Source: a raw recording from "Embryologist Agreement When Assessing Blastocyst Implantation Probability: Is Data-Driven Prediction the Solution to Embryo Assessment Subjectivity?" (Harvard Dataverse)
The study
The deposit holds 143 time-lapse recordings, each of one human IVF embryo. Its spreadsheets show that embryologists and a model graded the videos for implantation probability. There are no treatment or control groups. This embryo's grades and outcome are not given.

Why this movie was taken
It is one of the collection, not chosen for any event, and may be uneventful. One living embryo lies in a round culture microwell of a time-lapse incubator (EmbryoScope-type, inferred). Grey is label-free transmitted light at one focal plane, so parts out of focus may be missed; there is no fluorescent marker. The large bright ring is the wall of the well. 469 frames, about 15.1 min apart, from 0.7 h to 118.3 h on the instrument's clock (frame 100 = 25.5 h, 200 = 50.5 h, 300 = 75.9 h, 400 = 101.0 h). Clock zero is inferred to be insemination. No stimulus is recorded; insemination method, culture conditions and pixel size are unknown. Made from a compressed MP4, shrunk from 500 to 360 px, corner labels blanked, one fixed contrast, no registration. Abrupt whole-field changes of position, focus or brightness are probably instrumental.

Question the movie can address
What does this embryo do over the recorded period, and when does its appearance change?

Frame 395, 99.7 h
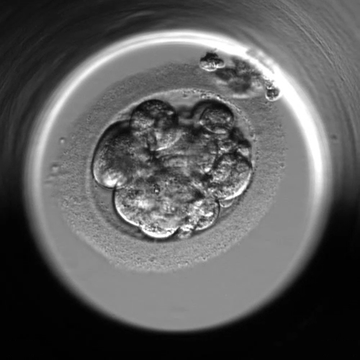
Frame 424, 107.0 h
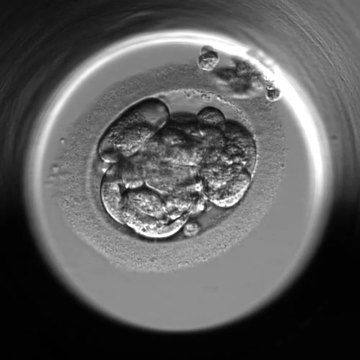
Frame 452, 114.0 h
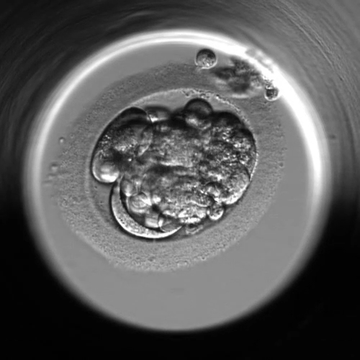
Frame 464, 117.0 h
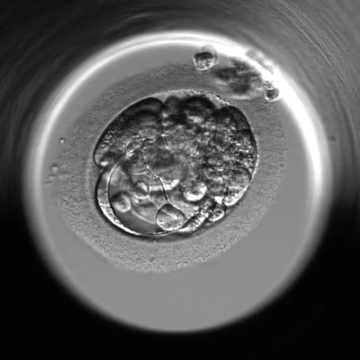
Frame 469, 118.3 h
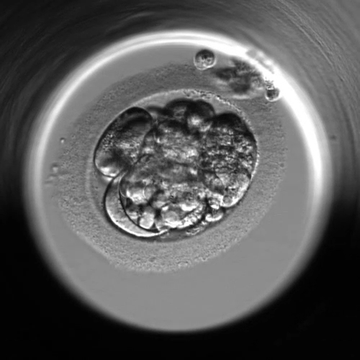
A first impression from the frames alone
Cavity at one site fills slowly and empties fast, three times, and the outer cell springs back. Seen: clear spaces open at about 105.7-107.3, 109.3-109.8 and 112.8-117.0 h, and each shuts within one or two frames. The third is by far the largest. At 117.0 h the outer cell is a thin sheet; by 118.3 h it is again a thick crescent with a narrow gap beneath it. Established: blastocysts pump fluid in behind tight junctions and can collapse spontaneously. Inference: a small, partly compacted, fragmented embryo reaches a pressure threshold at one weak junction, leaks and reseals. The first cycles occur before any full blastocyst exists, so this may be a leak-and-reseal cycle at the very onset of cavitation, which is less often described than collapse of expanded blastocysts.

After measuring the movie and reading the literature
Early embryo cavity fills slowly, empties suddenly, refills
In one slow, fragmented human embryo a fluid-like space under an outer cell grew for over four hours, vanished between two frames 15 minutes apart and began to reopen; it looks like an early blastocyst collapse, which is already documented, and two smaller openings before it were seen by eye but not confirmed by measurement.

What the evidence does not reach comes first. The claimed fill-and-empty cycle was measured in 1 of 3 events. The two earlier openings are visible by eye but do not separate from ordinary cell movement in the traces. Leakage, pressure and resealing need tracer dye, labels and other focal planes, and could not be tested.

This embryo is late and untidy: on day 5 it is a knobbly cluster with fragments, not a smooth morula. A clear space under a crescent-shaped outer cell widens from frame 447 to 464, about 4.3 h. The cell over it thins from about 11 px to 5 px while the lobe swells. One frame later the space is gone and the cell is thick again; by 466-469 a narrow gap has returned. Inside the embryo this is the largest step in frames 400-469. The static field does not shift by more than 0.1 px, although its residual peaks one frame later, at 466.

At frames 419-425 thin clefts outline an inner cell and close by 427. At 431-435 a slit opens and is shut at 436, while a lower cell leaves the plane. The later outer cell is the left neighbour of the first site, having spread across it. The picture of one springy cell cycling three times is therefore narrowed to one measured collapse.

Early spontaneous collapse of a small blastocoel explains it best. Several convex cells line the gap, which fits a space between cells better than a vacuole. Against full loss of fluid to the outside, the lobe gives back only about 40% of its gained sector area, and the outer cell's cross-section is not conserved; movement through the plane or internal redistribution may contribute. THWI_265 shows an unmistakable collapse with refilling; none was seen in sampled frames of PVPT_1122 or in YCLX_763. That both collapses fall on frame 465 is probably coincidence, but a handling trigger is not disproved.

The record does not mention the event, and the associated paper was not found. PMC11247853 already reports collapse before full blastocyst formation, first at 106.6 +/- 8.2 h, with slow blastulation. What is left is one detailed example in a fragmented embryo, and an unproved hint that cycles begin at cell-contact clefts. Single-plane, compressed images could create or hide such clefts; they could not readily produce the long third filling.

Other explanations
1. Focus or stage artefact: displacement 0.1 px or less at 463-467; the embryo alone changes strongly. A residual peak of 1.92 at 466 is reported against this dismissal. About 3% for event 3.
2. The gap moved out of plane by cell movement: about 10% for event 3, where contour and wall change together; about 35% for event 2, where a lower cell leaves the plane; about 25% for event 1.
3. Vacuole inside one cell: event 3 is bordered by several convex cells; event 1 clefts follow cell borders; about 5%. Overlying cells keep it above zero.
4. Fluid shifted inside the embryo, not lost outside: supported by incomplete shrinkage of the lobe; volume not measured; about 20% for event 3.
5. A dividing wall cell opens the layer: no clear division seen at 464-465; 15 min spacing cannot rule it out. This is a possible cause, not an exclusive alternative.
6. Dish handling as the trigger: this embryo and THWI_265 both collapse at frame 465 (about 117 and 116 h on separate clocks), and YCLX_763 has its largest change there. No static-field displacement in the three. Probably coincidence; not disproved, since the clinic log is not available.

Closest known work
NEAREST, opened (passages): PMC11247853, 3288 biopsied blastocysts, counts collapses before and after full blastocyst formation. First pre-full-blastocyst collapse at 106.6 +/- 8.2 h, with delayed full blastocyst formation and prolonged blastulation. Same: collapse during early cavitation, day 5, refilling, slow embryo. Different: all of those became biopsied blastocysts; this one is fragmented, poorly compacted, with a one-sided cavity. It also cites Cimadomo et al. for collapse in over 50% of embryos after start of blastulation (cited paper not opened).
PMC10546075 (passages opened): meta-analysis of spontaneous collapse; mechanism called unclear; cites failed sodium pumping or cell junctions. No early local cycles in the passages read.
PMC13059644 (passages opened): records minor and major collapses with partial compaction and fragmentation. Does not trace single cavities in the passages read.
PMC10656516 (abstract only): pressurised fluid opens microlumens at cell contacts that merge into one lumen. Vesicles and theory.
LEFT AS NEW: one frame-by-frame trace of wall thinning and thickening in a fragmented embryo; the suggestion of earlier cleft cycles is not established.

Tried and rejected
Whole-embryo silhouette by local texture: in the main movie the outline followed the inner zona, not the cells, so areas are not used; it did register the THWI_265 collapse (25796 to 23367 px2), with imperfect outlines. Smooth-pixel count: detects event 3, not events 1 and 2, and is also high near frames 380 and 398, where no clear cavity was seen. Automated dark-gap width: unstable where cells overlap; only wall thickness and outer radius are used. Shared frame number 465 checked as handling: no displacement, small residual peak at 466. Frames 380-409 inspected for similar cavities in a sample: cell movement at 394-397, no clear cavity. RAW DATA: one plane of a compressed, downsized MP4 at 15 min spacing. Compression and resizing cannot produce a 17-interval trend with coordinated wall and contour change, but the single plane could create or hide small clefts, and spacing hides whether loss took seconds or 15 min. The range examined frame by frame was 412-469.

